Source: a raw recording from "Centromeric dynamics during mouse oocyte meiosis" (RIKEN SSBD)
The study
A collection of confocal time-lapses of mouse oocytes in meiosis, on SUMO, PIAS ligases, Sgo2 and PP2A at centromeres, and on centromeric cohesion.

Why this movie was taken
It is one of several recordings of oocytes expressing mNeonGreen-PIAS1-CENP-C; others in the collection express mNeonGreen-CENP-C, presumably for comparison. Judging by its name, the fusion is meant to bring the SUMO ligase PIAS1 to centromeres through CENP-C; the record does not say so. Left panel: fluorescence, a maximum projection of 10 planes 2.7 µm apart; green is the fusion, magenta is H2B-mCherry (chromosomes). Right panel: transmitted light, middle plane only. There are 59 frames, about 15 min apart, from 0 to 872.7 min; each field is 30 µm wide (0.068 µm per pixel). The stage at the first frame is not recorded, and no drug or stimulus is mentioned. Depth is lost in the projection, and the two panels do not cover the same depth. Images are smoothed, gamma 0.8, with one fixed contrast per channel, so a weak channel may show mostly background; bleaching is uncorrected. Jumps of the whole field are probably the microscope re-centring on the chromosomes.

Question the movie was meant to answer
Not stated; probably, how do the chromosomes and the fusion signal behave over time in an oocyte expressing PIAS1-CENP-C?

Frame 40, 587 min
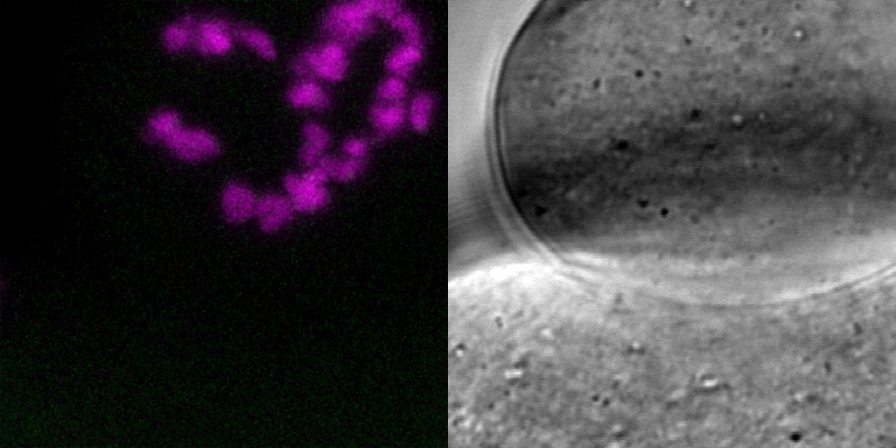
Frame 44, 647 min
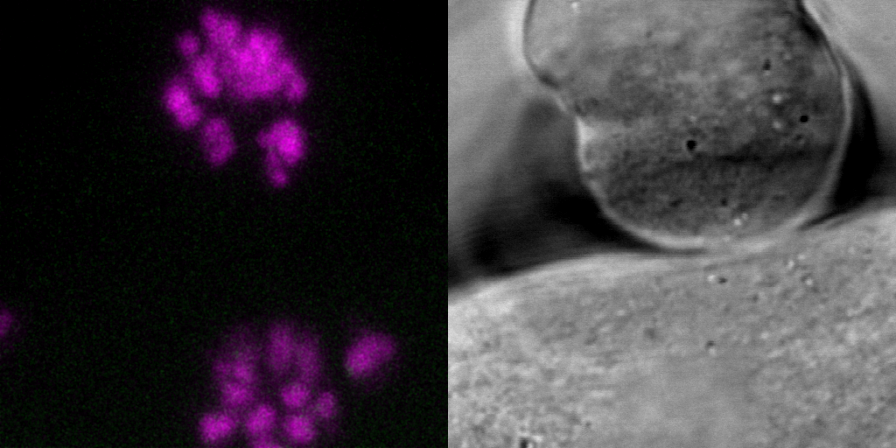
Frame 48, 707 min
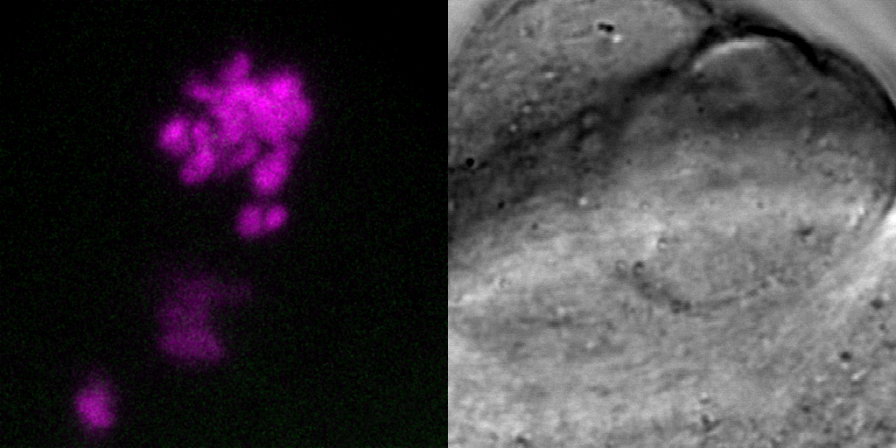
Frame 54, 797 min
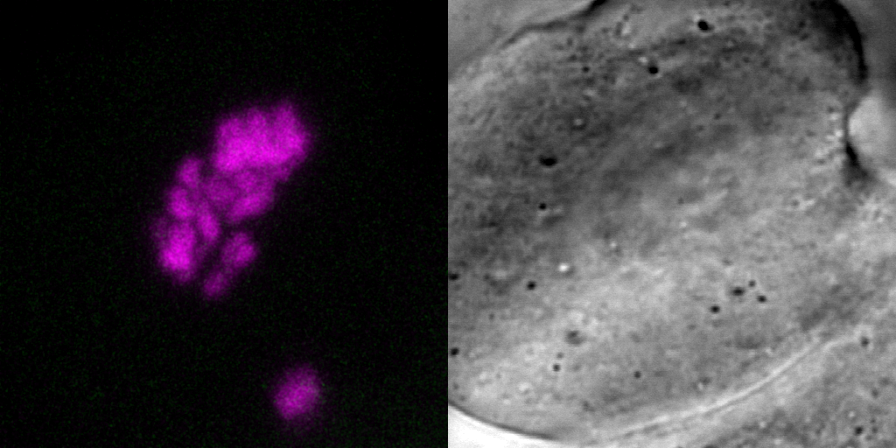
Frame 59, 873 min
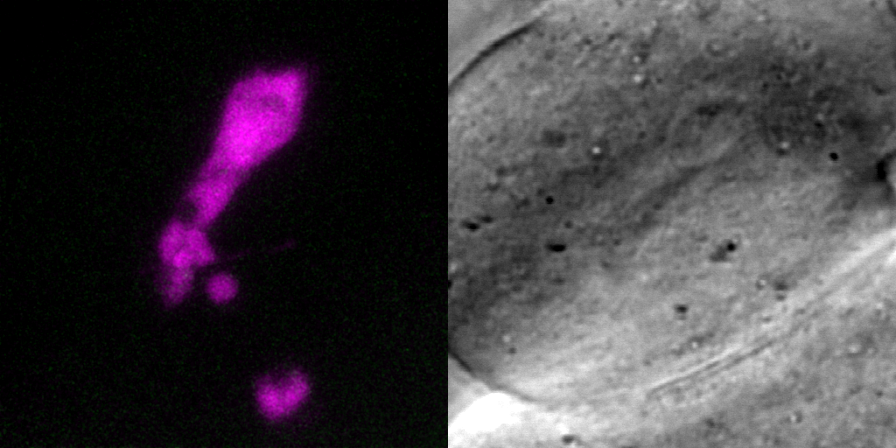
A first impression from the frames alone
Upper-cell chromatin fuses and is drawn out into a tapered, bridged mass with a transient terminal knob. Seen: lobes distinct at 813 min merge into a smooth tapered cap by 828 min. A small knob on a neck caps it at 843 min, and at 873 min the cap is paddle-shaped with a dimmer patch and is still joined to the lower lobes by a thick bridge. The set lengthens from about 15 to 19 µm in under an hour after hours of slow change. Inference: directional pulling on chromatin that cannot resolve, for example an anaphase attempt with unresolved cohesion or catenation, or contraction in a dying cell. Excess SUMOylation could plausibly affect topoisomerase II or condensin, but nothing here measures that.

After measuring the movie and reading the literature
Polar-body chromosomes merge and stretch late in recording
In one recording, about seven hours after a mouse egg cell's first division, the chromosomes in the small discarded cell (the polar body) came to look like one smooth mass and were drawn out, mostly within 15 minutes; what did it is unknown, and nothing shows that the introduced protein was the cause.

What is untested comes first. The movie has no marker for microtubules, nuclear envelope or cell death, and none of the five other movies opened shows a polar-body set clearly at the same age. The cause is therefore inference, and the claim covers one polar body.

After anaphase I a mouse oocyte discards one chromosome set in the first polar body, a cell described as deteriorating (PMC6680117; PMC3179692). Here anaphase falls at 406-421 min, and the set can be followed inside the extruded cell from 587 min.

The first reader's description holds. The set lengthens slowly from 13.0 µm at 707 min to 15.3 at 813, then to 16.4, 19.7 and 19.9 µm in the next three frames, and ends at 18.9. The gain is present at every threshold tried. Lobes give way to a smooth cap; a knob lasts two frames; the last frame shows a dim patch, a bridge and a faint thread about 5 µm long. Texture contrast falls from 0.16-0.19 to 0.10. Of 67 chromosome sets in the other movies none is both this long and this smooth, against 3 of 16 here, frames 57-59.

Some measurements weaken the word "fuses". Bright lobes do not fall steadily in number, one earlier frame already had a smooth cap (frame 46), and an ordinary packed plate reaches a texture of 0.113. The projection can overlay neighbours, so true fusion is not shown; close packing is. Projection and tilt could also add to the slow lengthening, but do not readily give the sudden jump, neck and thread. A lone object in the field keeps its size, and saturation and repeated frames are ruled out.

I favour an ageing polar body whose packed chromosomes are deformed by force inside the cell, at about one half. A failed spindle-driven division is near 30%: the shape suggests pulling, but there is no plate, no paired masses, no furrow, and the set shortens at the end. Nucleus formation is near 15%; projected area falls where swelling would be expected.

The proposed link to excess SUMOylation is not supported. Green signal on the set is weak, about twice its surroundings, and could be bleed-through; no control of equal age exists.

The record is silent on this. The likely source, Ding et al. 2018, was seen only as a citation. The nearest paper opened, PMC6680117, names the deterioration; what remains new is this shape sequence in a single cell.

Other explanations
1. Spindle-driven failed second division in the polar body, about 30%. For: narrowing and lengthening on one axis, drawn-out tip, bridge, thread, streaks along the axis in transmitted light (weak). Against: no plate beforehand, no two equal masses, no furrow, shortening in the last frame. Needs tubulin; cannot be run.
2. M-phase exit with one nucleus forming from unsegregated chromosomes, about 15%. For: smooth texture, dim patch at 873 min, faint ellipse in transmitted light at 843. Against: no swelling; projected area falls from 83 to 70-71 µm². Needs lamin; cannot be run.
3. Projection, tilt, focus or saturation as the whole cause, about 5%. A maximum projection with 2.7 µm steps can make overlapping chromosomes look merged, and tilt can give part of the slow lengthening and some loss of texture. It does not readily give a 3.3 µm jump at all thresholds, the tapered neck or the thread.
4. A PIAS1-CENP-C effect, for example through topoisomerase II or condensin: no test possible here; not supported, under 5%. One cell, no age-matched CENP-C polar body, weak green signal that could be bleed-through.

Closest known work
Nearest opened: PMC6680117 (keyword passages). Same: live mouse eggs, H2B-mCherry and CENP-C-EGFP, and the first polar body is called deteriorating after anaphase I. Differs: the passages read do not follow its chromatin. Left as new: only the shape sequence (smooth mass, knob, bridge, thread) and its timing, in one cell. PMC3179692 (keyword passages): polar bodies destined for degeneration; no chromatin stretching in the passages read. PMC12436617 (keyword passages): cites the likely source; about the oocyte. PMC9194678 (keyword passages): SUMO and PML near oocyte chromosomes, not polar-body chromatin. PMC7276528 (not opened, abstract): topoisomerase II and anaphase threads; similar-looking threads only.

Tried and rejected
Checked duplicated frames, saturation, fixed, adaptive and swept thresholds, summed projected brightness and the lone object; none explains the change. Compared 67 sets in five movies: it separates the length-plus-texture combination, but shows that low texture alone is not diagnostic. Lobe counts rejected as evidence of merging, as they do not fall steadily. PIAS1 L22 frames 36-42 considered as a second case and rejected as out of focus and cropped. L18 rejected as a full negative control because it is too young. Streaks and ellipse in transmitted light too weak to call a spindle or nucleus. Ten searches found no account of this sequence.
Corrected from my first draft: total H2B cannot be read from a maximum projection; the green signal is not flat; the lone object does vary in outline.

